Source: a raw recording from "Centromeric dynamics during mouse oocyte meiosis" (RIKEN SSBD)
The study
Confocal time-lapses of mouse oocytes in meiosis, on SUMO, PIAS ligases (SUMO ligases), Sgo2 and PP2A at centromeres, and on centromeric cohesion.

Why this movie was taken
It is one of several recordings of oocytes expressing dominant-negative PIAS tethered to kinetochores through CENP-C, with a Rec8 fragment as linker. Rec8 is a meiotic cohesin subunit. Here the linker is, by its name, the cleavable version (Rec8f); companion movies use a non-cleavable version, Rec8f(nc). The set appears meant for comparing the two, but the record does not state the purpose. Left panel: green is mNeonGreen on the fusion, magenta is H2B-mCherry (chromosomes), as a maximum projection of 10 planes 2.6 µm apart, so depth is lost. Right panel: transmitted light, middle plane only. Field 30 µm, 0.119 µm per pixel. 145 frames about 5.58 min apart, 0 to 803.2 min; no printed clock. The stage at the first frame is not recorded. Jumps of the whole field are probably microscope re-centring. Images are smoothed, gamma 0.8, with fixed contrast per channel, so a weak channel can show mostly background; bleaching is uncorrected. Two frames are missing and black.

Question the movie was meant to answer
Where is the fusion's signal relative to the chromosomes, does it change over time, and how do the chromosomes behave in an oocyte expressing it?

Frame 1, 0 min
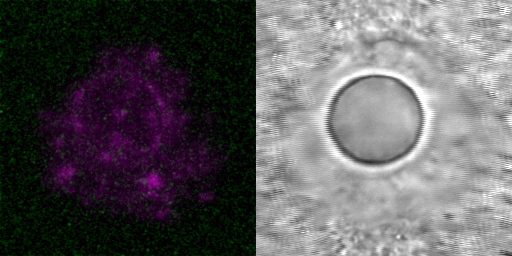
This is a fully grown mouse oocyte still in prophase I arrest, with its nucleus (the germinal vesicle) apparently intact. Smooth nucleoplasm surrounds one large spherical nucleolus, about 11 µm across, with granular cytoplasm beyond. H2B-mCherry shows uncondensed chromatin spread through the nucleus, with a few brighter clumps, probably heterochromatin, and a thin, broken rim along the nucleolus; no individual bivalents are visible.

In mouse oocytes generally, high cAMP restrains CDK1. Once it falls, the nuclear envelope breaks down, bivalents condense and a spindle aligns them. At anaphase I, separase cleaves Rec8 cohesin along the arms, freeing homologues, while Sgo2–PP2A keeps centromeric Rec8 dephosphorylated and uncut, holding sister chromatids together until meiosis II.

The experiment places dominant-negative PIAS at kinetochores through CENP-C, presumably to disturb local SUMOylation and perhaps this protection. The Rec8f linker should let separase sever the tether, so the inhibitor could act in meiosis I and then be released. If the fusion is built in the order of its name, mNeonGreen-PIAS(dn)-Rec8f-CENP-C, mNeonGreen sits on the inhibitor's side of the linker, so a cut should remove both from the centromere together.

For now mNeonGreen is speckle at background level, inside and outside the nucleus, with no convincing centromeric foci. The fusion may be scarcely expressed yet, or too dilute to detect.

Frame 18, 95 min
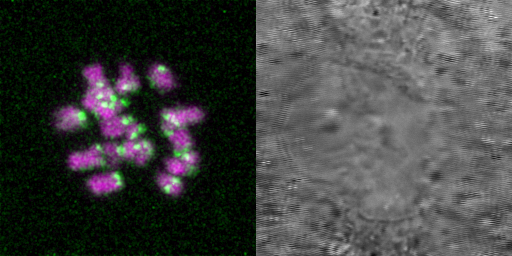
The oocyte has left prophase arrest and entered meiosis I. Its chromatin already thickens by 45 min, yet nuclear outline and round nucleolus are still there at 50 min; by 56 min the nucleolus has collapsed to a remnant and H2B-mCherry chromatin pulls into thick, bright masses. Germinal vesicle breakdown probably falls in that short window, driven by CDK1, which in oocytes generally disassembles the envelope and nucleolus and activates condensin. By 95 min the chromosomes are mostly compact, separate bodies, presumably bivalents.

mNeonGreen foci are absent at 56 min, faint at 61 min, and near full brightness by about 73–95 min as sharp spots, often paired, many at chromosome ends. Mouse centromeres are near-terminal, so this fits CENP-C targeting to centromeres or kinetochores. In companion oocytes the foci also appear within about 12 min of breakdown, although breakdown comes at quite different recording times. The fusion is therefore more likely admitted to chromosomes, or enabled to bind, by entry into M phase than slowly filling up from new translation.

Several outer chromosomes point their foci inward and their arms outward, resembling the early prometaphase arrangement around a forming spindle described in other mouse oocytes. The spindle is unlabelled, so this remains a guess.

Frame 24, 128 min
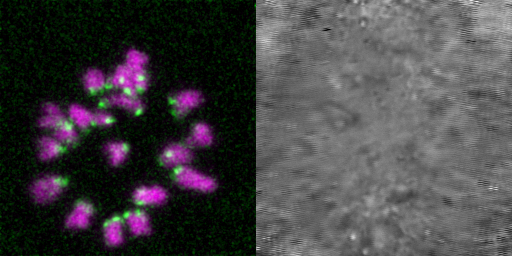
The oocyte is opening its chromosomes into a ring, as expected of early-to-mid prometaphase I. At 95 min bivalents still filled the middle of the group. From about 106 min they move outward steadily, and by 128 min the group has widened from roughly 17 to 22 µm around a nearly empty core with one bivalent left in it. Because this is a depth projection, the empty core means few chromosomes lie above or below it, so this is a belt rather than a shell.

In other mouse oocytes, a growing microtubule ball carries chromosomes on its surface into such a "prometaphase belt", with chromokinesins pushing arms outward. The inward-facing mNeonGreen foci and outward arms now fit this much better, probably viewed roughly along the future spindle axis.

The foci persist at chromosome ends without clear loss, consistent with inactive separase and an intact tether. So far, the fusion has not prevented this rearrangement.

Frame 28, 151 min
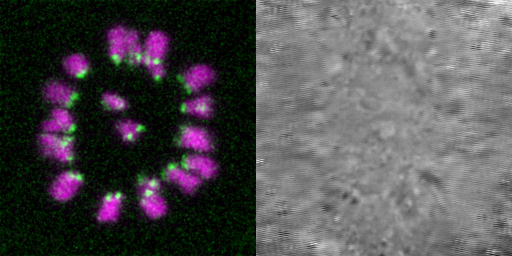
The oocyte is now tidying its prometaphase belt rather than widening it. The outer diameter stays near 22 µm while crowded bivalents spread into nearly single file: the large cluster resolves into side-by-side bodies, an overlapping pair on the opposite side separates, and the core clears to about 12–15 µm across. In other mouse oocytes, lateral microtubule contacts and chromokinesin forces on the arms arrange bivalents this way, probably here too.

Not every chromosome has joined. One small body on the ring's inner edge separates from its neighbours by about 145 min and drifts toward the central bivalent, leaving two inside. They may lie toward a future pole, above or below the belt.

Several bivalents carry two inward mNeonGreen foci about 1 µm apart around the ring, probably homologous centromeres. If we look down the spindle axis, stretched bi-oriented pairs should instead separate in depth, so stable bi-orientation seems unlikely yet. The foci persist, giving no sign of tether release.

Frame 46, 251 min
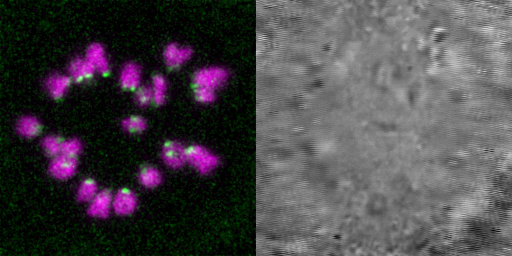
The oocyte is loosening its prometaphase belt without yet forming a tight metaphase plate. The belt holds until about 184 min, with two bivalents inside it. The smaller of these carries mNeonGreen foci at both ends from about 156 to 206 min, an early hint that its homologous centromeres are pulled apart. One bivalent moves inward from the rim by 201 min, others follow, and by 234–251 min the chromosomes form a ragged group up to about 25 µm across. The two inner bodies meet at about 229–240 min, then part; by 251 min one is still central and the other probably lies about 3 µm away, beside a slender bivalent.

In other mouse oocytes, the microtubule ball elongates into a bipolar spindle around this stage, and bivalents leave the belt as kinetochores exchange lateral contacts for end-on ones and correct errors. That is probably happening here, although a tilting spindle could also distort the projected ring.

Many mNeonGreen foci still face inward, but more now lie over the chromosome body, as expected if bivalents are turning. The chromosomes' total mNeonGreen signal has dropped by roughly a third since 151 min while H2B-mCherry stays steady. Slow bleaching or gradual loss of the fusion could do this. Separase is an unlikely cause, because no homologues separate and companions with a non-cleavable linker fade in the same way.

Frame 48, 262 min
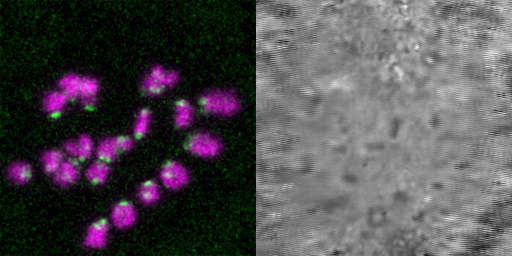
The oocyte is breaking up its belt further, and individual bivalents now cross the formerly open core. By 257 min one has left the rim and sits beside the central bivalent. By 262 min, allowing for a shift of the whole group, it has moved about 3 µm further in, and another from the opposite side has also entered. A loose chain now spans the core while the outer file of bivalents largely keeps its order. That selectivity argues against tilt of the group as the sole cause, and fits kinetochores gaining or correcting end-on attachments, though the microtubules are unseen.

One slender bivalent now carries mNeonGreen foci at opposite ends, about 3 µm apart, with chromatin stretched between them. Its homologous centromeres are probably being pulled apart, as in bi-orientation. Most others still show their foci together on one side, so attachment looks unsynchronised. Foci persist and no homologues separate, giving no sign of separase activity.

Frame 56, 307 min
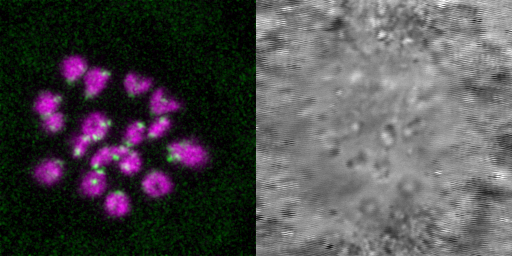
The oocyte is now drawing its scattered bivalents together, with no metaphase plate yet. The group narrows from about 27 to 21 µm at its widest. The largest step falls between 268 and 279 min, when the outlying body rejoins the rest. Bivalents then regroup into a central cluster of five or six inside a loose outer loop. In other mouse oocytes, kinetochore pulling and chromokinesin pushing on a bipolar spindle congress chromosomes this way, though some narrowing could be spindle turning in the projection.

The slender bivalent keeps mNeonGreen foci at opposite ends until at least 284 min, supporting sustained tension. By 307 min several slender inner bivalents share a similar tilt, some with foci at both ends, hinting at a common pulling axis partly in the image plane. Outer bivalents are rounder or still face their foci inward, so bi-orientation remains uneven.

Foci persist and homologues stay joined, giving no sign of separase activity or of the tether being released.

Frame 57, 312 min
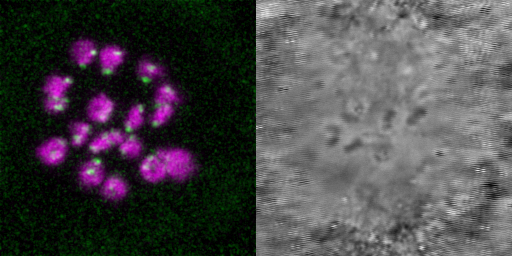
The oocyte still has no metaphase plate, but more of its bivalents now seem to share one pulling axis. After allowing for a shift of the whole field, most keep their neighbours. At 307 min the common tilt was clearest in the inner bivalents. At 312 min several along the upper rim also carry mNeonGreen foci on two sides, about 1–2.5 µm apart and tilted much like the inner slender ones. This strengthens the idea of a spindle axis partly in the image plane, with more homologous centromeres probably pulled toward opposite poles, though the spindle is unseen.

Congression remains uneven. The stout outlying bivalent moves about 3 µm along the rim to abut or overlap its neighbour, and its bright inward foci are no longer distinct. The large central body parts from a slender neighbour and loses its conspicuous foci. Both have probably turned in depth; tether release should not affect single bivalents. Homologues stay joined, so separase still appears inactive.

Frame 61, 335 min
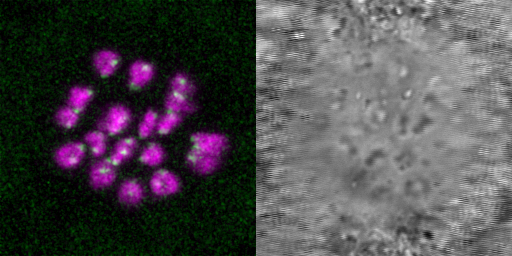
The oocyte keeps its slender inner bivalents under what looks like steady tension, but the group as a whole makes no progress toward a metaphase plate. Several inner bivalents hold their shared tilt throughout, one with mNeonGreen foci near both ends at 335 min. This fits a lasting pulling axis partly in the image plane. The central body and its small neighbour meet at about 318–329 min and part again, perhaps by kinetochore-driven jostling.

Congression even reverses at the edge. The two outlying bodies that overlapped at 312 min separate progressively. The inner one joins the lower rim, while the outer one ends about 6 µm from it, beyond the loop. This outer body is now two-lobed, perhaps two overlapping bivalents, with several foci facing the group. It may have lost or be exchanging attachments, though the microtubules are unseen.

The returning foci support the earlier reading that it had turned in depth rather than lost the fusion. No homologues clearly separate.

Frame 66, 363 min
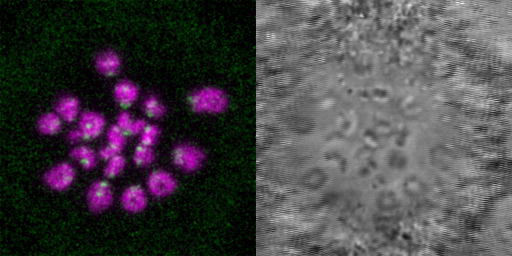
The oocyte is sorting its bivalents into a compact core and a loose outer ring, still without a metaphase plate. Bivalents along one rim move inward, and by 357–363 min a core of about eight slender bivalents is packed tightly, some with mNeonGreen foci at both ends. These are probably under bipolar tension. The outer bivalents look rounder, often with foci facing the core, so their attachments are probably still lateral or incomplete, although some could be stretched in depth. In other cells small chromosomes often sit centrally, so size may contribute.

The two-lobed outlier was indeed two bivalents. They part from 340 min, reach about 7 µm apart by 351 min, then hold that distance, so this was a quick relocation, perhaps after an attachment was lost. Each is bivalent-sized, and roughly 20 bodies are now countable, matching the expected 20 bivalents. Homologues therefore appear still joined and separase inactive, with foci persisting.

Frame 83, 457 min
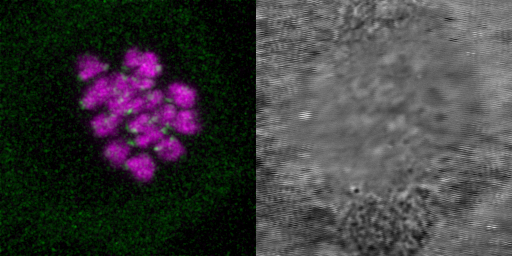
The oocyte is now pulling its bivalents together along a clearer common axis, though it still lacks a narrow metaphase plate. Inner bivalents stood upright until about 379 min, look mixed at 396, and lie crosswise by 413. At 441 min several are parallel and slender, about 3–4 µm long, some with mNeonGreen foci at both ends, strong evidence of bi-orientation. By 457 min that axis has tilted and the bivalents overlap more.

This weakens my reading of a lasting pulling axis: the spindle probably turned or was still organising its poles. The outer ring roughly kept its layout, arguing against simple in-plane rotation of the whole group.

Congression is uneven in time. The distant bivalent approaches its neighbour at 379 min, moves away again, then rejoins between 424 and 441 min, when the group shrinks to about 14 by 17 µm. Many outer bivalents stay rounded with inward foci, so probably lack bipolar tension in this plane. Foci persist and no homologues visibly separate, so separase still appears inactive.

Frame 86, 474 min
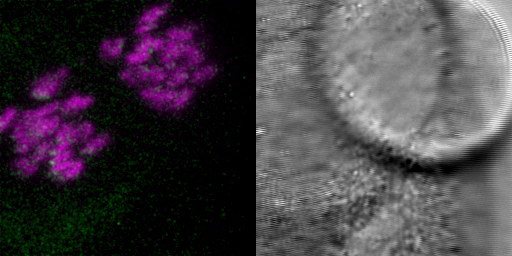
The oocyte has entered anaphase I, pulling its homologues apart abruptly. The bivalents still form one compact group at 463 min. By 469 min two sets of slender chromosomes, aligned along a shared axis, lie about 11 µm apart centre to centre, and by 474 min about 16 µm, with no chromatin bridging the gap. Such synchrony implies APC/C activation and separase cutting arm Rec8. Most bivalents were therefore probably already bi-oriented; I likely over-read the rounded outer ones as lacking tension, because an oblique spindle foreshortens them.

Some mNeonGreen foci lie at poleward ends at 469 min, consistent with kinetochores leading. The foci then look sparse and faint, but H2B-mCherry dims too, and each set keeps about the same ratio of mNeonGreen to H2B as the bivalents had just before. The dimming is therefore mostly chromosomes moving in depth. No burst of fusion loss accompanies homologue separation, so if separase cuts the Rec8f tether here, it cuts too little, or the fusion is replaced too fast, to show.

A rounded, sharply edged profile now surrounds the upper chromosome set, possibly a cortical bulge forming the first polar body. Cytokinesis is not yet evident. So far, the fusion has not blocked homologue separation.

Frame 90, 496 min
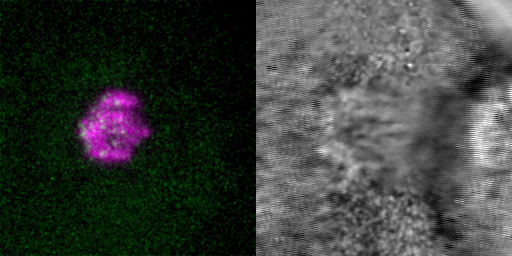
The oocyte is finishing meiosis I: its homologue sets stop racing apart, and the retained set gathers into a compact cluster. Separation slows to about 17–18 µm by 480 min, as in late anaphase. The other set, already dimmer, is out of view by 491 min, probably outside the imaged depth or field inside the polar body.

A rounded body now lies beside the oocyte, with a cleft between them and the retained chromosomes on the granular-cytoplasm side. This fits first polar body cytokinesis, although the bridge and its severing cannot be resolved. Slender rods aligned with the division axis, about 12 µm across as a group at 480 min, tighten to roughly 8–9 µm by 496 min. Falling CDK1 and shrinking spindle forces probably drive this clustering.

mNeonGreen foci become clearer at 496 min, several on the side facing away from the polar body, as expected of leading kinetochores. Relative to H2B, mNeonGreen on the retained set stays at its pre-anaphase level through 491 min and is slightly higher at 496 min. Most of the centromeric fusion has thus survived anaphase I, or been renewed. If mNeonGreen and the inhibitor share one side of the linker, as the name implies, the inhibitor is probably still there too.

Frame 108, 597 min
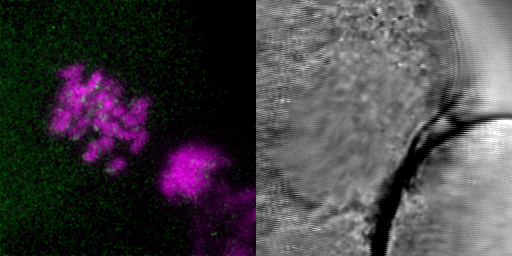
The oocyte is moving into meiosis II: after a brief compact stage, its retained chromosomes spread apart again. The group is tightest at about 513 min, roughly 7 by 9 µm. It loosens by 530–547 min, reaches about 14 by 16 µm at 563 min, with separate short rods, and draws in slightly by 597 min. In other mouse oocytes, an interkinesis of about 40 min with partial decondensation follows anaphase and telophase, without S phase, and chromosomes then individualise for prometaphase II (PMC6680117). The timing fits: CDK1 activity is probably rebounding and a second spindle forming, since a smooth, granule-poor zone surrounds the chromosomes, but no metaphase plate is evident.

The fusion gathers at chromosomes during the compact stage. mNeonGreen roughly doubles relative to H2B between 496 and 535–541 min, then halves again by 552 min as the group opens. Overlap of crowded chromosomes cannot explain a change in this ratio, and bleaching cannot explain the rise. Centromeres probably hold more CENP-C fusion while CDK1 is low, then shed it on entry into meiosis II. Thereafter the weaker foci stay roughly constant to 597 min.

The other homologue set reappears beyond the cleft from about 575 min as a blurred mass about 7 µm across, supporting its exit into the first polar body. It carries proportionally less mNeonGreen than the retained set.

The rods overlap too much to count, so I cannot tell whether they are joined sister pairs or prematurely separated chromatids, the main test of whether centromeric cohesion survived.

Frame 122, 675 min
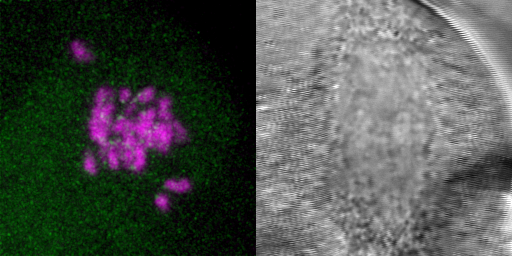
The oocyte is building what looks like a meiosis II spindle, but its chromosomes are scattering along it instead of aligning. The granule-poor zone becomes elongated, about 10 by 18–20 µm at 675 min. Small bodies project from the group at 608–625 min, lie close to it again at 636, then leave: one by 647, two by 664. By 675 min these two lie about 9 µm from the group's centre and a third about 11 µm away on the opposite side, near the zone's presumed ends.

Prometaphase II dyads awaiting congression could do this: in normal mouse oocytes a few travel up to 15 µm from the centre before aligning (PMC6680117). But those oocytes finish congression about 2.5 hours after anaphase I, and here nearly 3.5 hours have passed. Single chromatids, which cannot bi-orient and drift toward poles, would suggest failed centromeric protection. The stragglers are small: each holds roughly 3% of the retained H2B-mCherry signal, against 5% expected for an average dyad and 2.5% for a chromatid. That leans toward chromatids, although small dyads might stray preferentially.

The polar body chromosomes recede from about 13 to 20 µm by 664 min, then leave view, probably as the cells shift or rotate. Faint mNeonGreen foci persist on the main group, at about the same strength relative to H2B as at 597 min.

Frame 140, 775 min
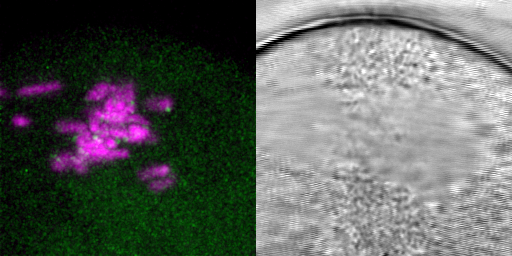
The oocyte still cannot gather its chromosomes at a metaphase II plate, although its spindle now looks well organised. The granule-poor zone turns by roughly 90°, mostly between 708 and 759 min. The cortex swings the same way, so much of this is probably the whole cell rotating. Faint fibres show within the zone at 742 min, and the chromosome rods turn to follow its new long axis, as expected if microtubules are orienting them.

Alignment does not improve. The set of stragglers keeps changing, usually with about four bodies detached at once, and at 775 min several still lie about 7–13 µm from the core, on both poleward sides. Some slender stragglers carry one mNeonGreen focus at the outer end, at 759 and 775 min, as if pulled toward one pole; at 742 min one instead faces the group.

This strengthens the case for single chromatids and failed centromeric protection. Although different bodies now take turns outside, each still holds only about 3% of the chromatin signal, nearer a chromatid's expected share than a dyad's. Dyads attached to one pole could look similar, and the core remains uncountable. Anaphase II looks unlikely: no synchronous two-way split occurs. Persisting foci show some mNeonGreen remains at centromeres.

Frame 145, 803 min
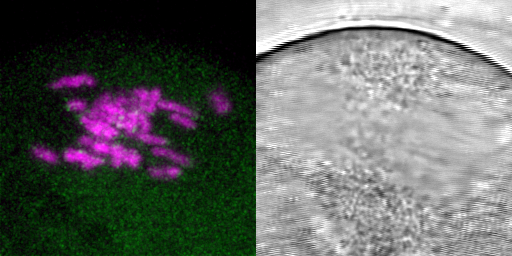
At the end of the recording, the oocyte still has no metaphase II plate: its stragglers shuttle between core and spindle ends. At 786 min, three bodies on one side lie about 11–16 µm from the core. At 792 min, two bodies on that side carry an mNeonGreen focus on the end facing the group, and by 798 min the chromosomes there have closed to about 7 µm, probably led by their kinetochores. At 803 min, slender rods again extend on both sides, parallel to the granule-poor zone.

These reversals suggest unstable attachments rather than lasting capture by one pole. Two neighbouring stragglers opposite move apart to about 3 µm by 792 min, but could be sister chromatids or unrelated chromosomes.

Other mouse oocytes align their dyads within about 2.5 hours of anaphase I (PMC6680117); about 5.5 hours have passed here. In companion oocytes with the same cleavable linker, broader, dyad-sized bodies do settle into a compact group. Prematurely separated chromatids, each about 3% of the chromatin signal, therefore remain my favoured explanation, though uncounted dyads with attachment errors could look similar. Persisting foci place some fusion at centromeres, and if the name gives its true order the inhibitor is still attached there; whether it escaped cutting or is newly made fusion cannot be told.

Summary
Mouse oocytes first separate homologues, while protected centromeric cohesin should hold sister chromatids together until meiosis II. This oocyte left prophase arrest between 50 and 56 min: its nucleolus broke down and its chromatin condensed. mNeonGreen then marked centromeric ends. By 128–151 min the bivalents formed a belt with mostly inward centromeres, probably around an unseen microtubule ball. The belt loosened after 184 min (251 min frame). Bivalents then congressed unevenly, some with foci at opposite ends, implying tension between homologues (335 min), but no tight plate was evident in projection. Homologues separated abruptly at 463–469 min, implying activation of the APC/C and separase. One set apparently left in the first polar body, and the retained set clustered by 496 min. From about 530 min the chromosomes spread again, in a granule-poor zone that probably contains the meiosis II spindle. No metaphase II plate formed by 803 min; chromosomes shuttled between a core and the zone's ends. Premature separation of sister chromatids is my favoured explanation, supported by the stragglers' small size, but it is unproven.

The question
The movie answers partly. Localisation is clear: mNeonGreen is undetectable on chromatin through 56 min, appears at 61 min just after nuclear breakdown, and forms sharp foci at centromeric ends by 95 min. The signal then changes in three ways. It fades about fivefold relative to H2B from 95 to 463 min while homologues are still joined; companions with either linker also fade steadily, so bleaching or turnover is likelier than tether cutting. It shows no extra drop at anaphase I (463–491 min). It roughly doubles on the clustered chromosomes at 508–541 min, halves by 552 min, and persists weakly to 803 min. Full release of the fusion at anaphase I is therefore excluded; partial cutting hidden by fresh fusion is not. If the name mNeonGreen-PIAS(dn)-Rec8f-CENP-C gives its order, the remaining foci still carry the inhibitor. Diffuse signal inside the oocyte rises late, but also with the non-cleavable linker, so it is not evidence of a cut. Homologues separate (463–474 min), but meiosis II alignment fails (675–803 min). In the three cleavable companions the chromosomes end compact, whereas two non-cleavable ones produce small stragglers, fewer than here. This oocyte is thus atypical of its own group, and its failure cannot be assigned to the fusion from one cell.

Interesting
1. Stragglers repeatedly reverse direction in meiosis II (675–803 min). They may be single chromatids, or dyads correcting attachments. Each holds about 3% of the chromatin signal, where an average dyad should hold 5% and a chromatid 2.5%; isolated bodies in cleavable companions hold about 4–6%. I favour chromatids, with the caveat that small chromosomes may stray most. Chromosome spreads with centromere counts, plus Sgo2 and Rec8 staining, would test this; TEV-cleavable Rec8 would give a reference for loss of cohesion.

2. Anaphase I starts without an evident tight plate, and the apparent pulling axis changes from upright to crosswise between about 379 and 413 min. The spindle may turn or reorganise its poles late, and the checkpoint may tolerate poor alignment. Confidence is low, because an oblique spindle could hide a plate. Full 3D imaging with labelled tubulin, poles and Mad2 would decide.

3. The fusion accumulates briefly on the clustered chromosomes between the two divisions (508–541 min), then leaves as they spread. Three companions, one with the cleavable and two with the non-cleavable linker, show the same pulse, so it does not depend on separase cutting. Low CDK1 may favour CENP-C loading, or fresh translation may supply uncut fusion just when an inhibitor was meant to be gone. Confidence is moderate for the pulse, low for its cause. Photobleaching recovery at this stage, a translation block, and a plain mNeonGreen–CENP-C control would separate these.

